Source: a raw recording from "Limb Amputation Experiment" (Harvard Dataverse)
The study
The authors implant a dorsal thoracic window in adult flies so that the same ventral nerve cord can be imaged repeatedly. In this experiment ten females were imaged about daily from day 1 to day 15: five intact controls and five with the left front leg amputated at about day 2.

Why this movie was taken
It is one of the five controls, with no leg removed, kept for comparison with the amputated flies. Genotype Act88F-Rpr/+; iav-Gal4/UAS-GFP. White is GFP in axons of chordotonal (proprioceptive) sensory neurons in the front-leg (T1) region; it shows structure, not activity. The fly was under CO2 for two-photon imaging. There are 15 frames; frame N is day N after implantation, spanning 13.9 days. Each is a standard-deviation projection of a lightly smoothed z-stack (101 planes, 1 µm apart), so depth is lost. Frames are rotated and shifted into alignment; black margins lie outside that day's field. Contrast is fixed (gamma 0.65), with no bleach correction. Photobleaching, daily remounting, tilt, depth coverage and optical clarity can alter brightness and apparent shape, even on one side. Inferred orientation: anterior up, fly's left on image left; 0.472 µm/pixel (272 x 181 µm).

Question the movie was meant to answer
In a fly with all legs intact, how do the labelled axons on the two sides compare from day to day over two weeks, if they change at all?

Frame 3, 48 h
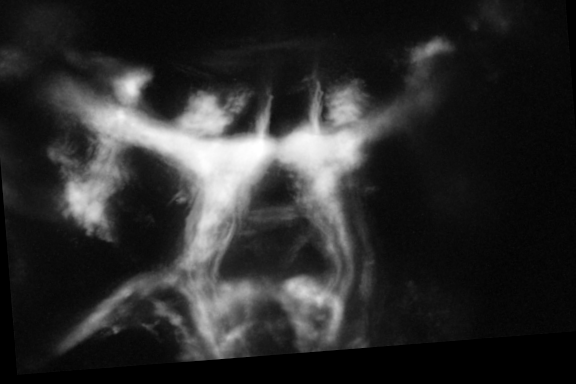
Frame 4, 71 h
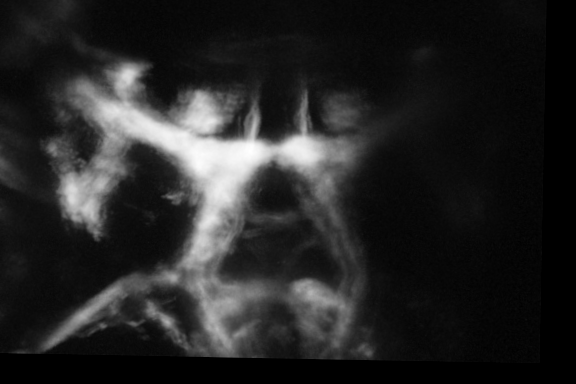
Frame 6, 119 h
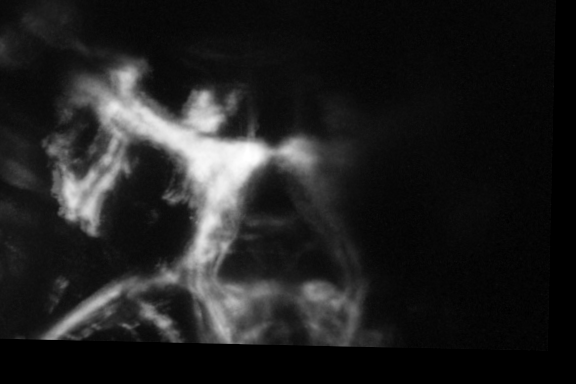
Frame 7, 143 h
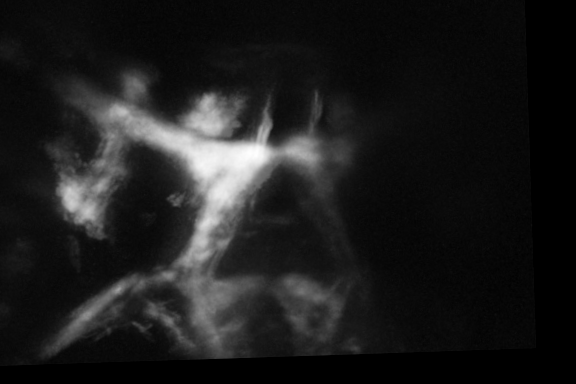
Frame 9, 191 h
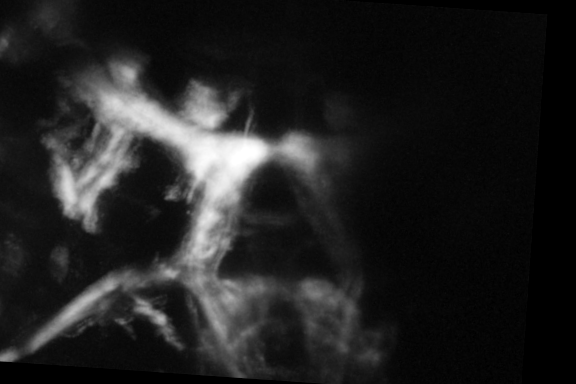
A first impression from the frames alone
Reversible dimming that spreads inward over the right side for days, then lifts. Frames: right signal falls from lateral to medial over 48-119 h, stays low to 191 h, and the inner territory returns within a day at 214 h and holds to 334 h. Established: adult axons are not expected to regrow this much in a day. Inference: something above the right side may scatter or absorb light for days, such as a wound response, displaced fat body or trachea, or swollen tissue under the window. If so, this is a slow host response to the implant. A shift in tilt or depth could also do it.

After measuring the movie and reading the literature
Organ shadow probably hides right-side nerves for days
In one uninjured fly imaged daily through a chest window, the right-hand nerve fibres faded from the outside in and the inner ones partly came back; the likeliest cause, not directly seen, is that organs which surgery pushes to the fly's right blocked the light.

The tests that would settle the cause could not be run: raw z-stacks, same-day remounting and direct imaging above the cord are not available. The change in brightness is seen; its cause is inferred, for one fly.

In this intact fly the right trunk and tuft fell from 96% to 8.5% of first-day signal between 24 and 48 h, and stayed at or below about 3% in 12 of 12 frames from day 4. The inner right territory fell more slowly to 5% by 119 h, stayed there for 4 of 4 frames, rose 3.8-fold in one day to 20%, and ended at 47%. The left kept 39-91%. The edge moved about 28 um inward, then back out. So the first reader's observation holds, except that recovery is partial and only inner.

The inner axons did not die and regrow: their fine pattern in dim frames matches the last frame at 0.47-0.73, against at most 0.41 in 73 of 73 frames from five other flies. A coarser match did not separate them and is withdrawn. The loss is a graded band across different structures, with x position alone explaining 70% or more of its variance in 11 of 13 frames. This suggests a shadow. Against a simple shadow, the posterior lobe at the same x is spared, and the fit is poor in frames 3 and 15.

The nearest paper opened is the source itself, PMC9411199. It says organs are pushed to the fly's right, that right-side fluorescence is slightly lower, likely through scattering by them, and that moving tissue occasionally occludes the cord. What is left as new is only the size and course of the effect in one control. The full loss appears in 0 of 5 other movies; a milder right lateral loss relative to right medial appears in 4 of 5, and relative to the left in 2 of 3 controls. I put shifting organs at about 70%.

Projection and remounting could have produced some or, less likely, all of it. A standard-deviation projection drops any structure leaving the 100 um stack, and the fly was remounted each day. Left-side geometry does not track the loss (frame 7, and frame 9 to 10) and the sides do not see-saw (p=0.52), but these tests are weak. Pose stays at about 20%. A slow host response has no direct support, and abrupt one-day changes speak against it (5%). Real loss of the outer trunk alone is not excluded (4%).

The value is a caution: in this preparation a right-side region can lose nearly all signal without amputation.

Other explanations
(a) Roll, tilt or shifted depth range between remounts, about 20%. For: daily remounting; blurred ghosts; spared posterior lobe; left tuft to midline shifts by up to 8 px. Against: frame 7 has the opposite left-side shift (-3 px) with equal right loss; frame 9 to 10 changes it by 2 px while right medial rises 3.8-fold; no left-right see-saw (Spearman -0.22, n=11, p=0.52). All are weak because baseline tilt is unknown. If the axial attenuation length reported for fly brain (41.7 um at 920 nm, PMC8846588) applied, a 20-fold loss inside the stack would need about 125 um of extra tissue, more than the 100 um stack; so pose must push structures out of range. That is my inference from another tissue.
(b) Slow host response (wound tissue, fat body growth, swelling), about 5%. For: inner loss builds over 3-5 days. Against: an 11-fold lateral loss and a 3.8-fold inner gain each within a day. Not directly tested.
(c) Real axon loss. Inner territory: under 2%, as the same fine pattern is present throughout. Outer trunk alone: about 4%; it never returns in 12 of 12 later frames, so it is not formally excluded.
(d) Bleaching: not the main cause; left keeps 39-91%.
(e) Saturation or registration: too small.

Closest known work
Nearest: PMC9411199 (opened, passages): same preparation and data; states right-side scattering by displaced organs and occasional occlusion. Left as new: only the multi-day course and size in one control fly.
PMC8846588 (opened, passages): in the fly head, air sacs and underlying tissue limit two-photon imaging; removing air sacs on one side reveals mushroom body there. Same principle; differs in being head, acute and deliberate.
PMC5830414 (opened, passages): chronic head window; surgery removes air sacs and fat bodies, and older flies have more fat bodies. No reversible one-sided shadow in the passages read.
PMC6197219 (abstract only, not opened): acute VNC imaging.

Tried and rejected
- Coarse pattern match as proof that fibres persist: withdrawn. Own dim frames 0.66-0.82 overlap Control_fly2 at 0.61-0.70, and the mirrored left half reaches 0.60. The finer version separates (0.47-0.73 vs at most 0.41), but f9 (0.47) and f6 (0.51) are close to the null.
- 'Right dimmer than left' in amputated flies: withdrawn, since the left reference is lost there by amputation.
- Left-right see-saw for roll: none, weak test.
- Foreshortening of the left half: -3 to +8 px, does not track the loss, matches 0.75-1.0 for tuft and midline; right-knot matches drop to 0.38 and were not used.
- Far-right background haze: near noise floor but confounded by halo.
- Granules: loss clear, recovery not.
- Sixth movie: limit reached; LR_fly2 and LR_fly5 untested.
- Literature searches: nothing closer than the source paper.

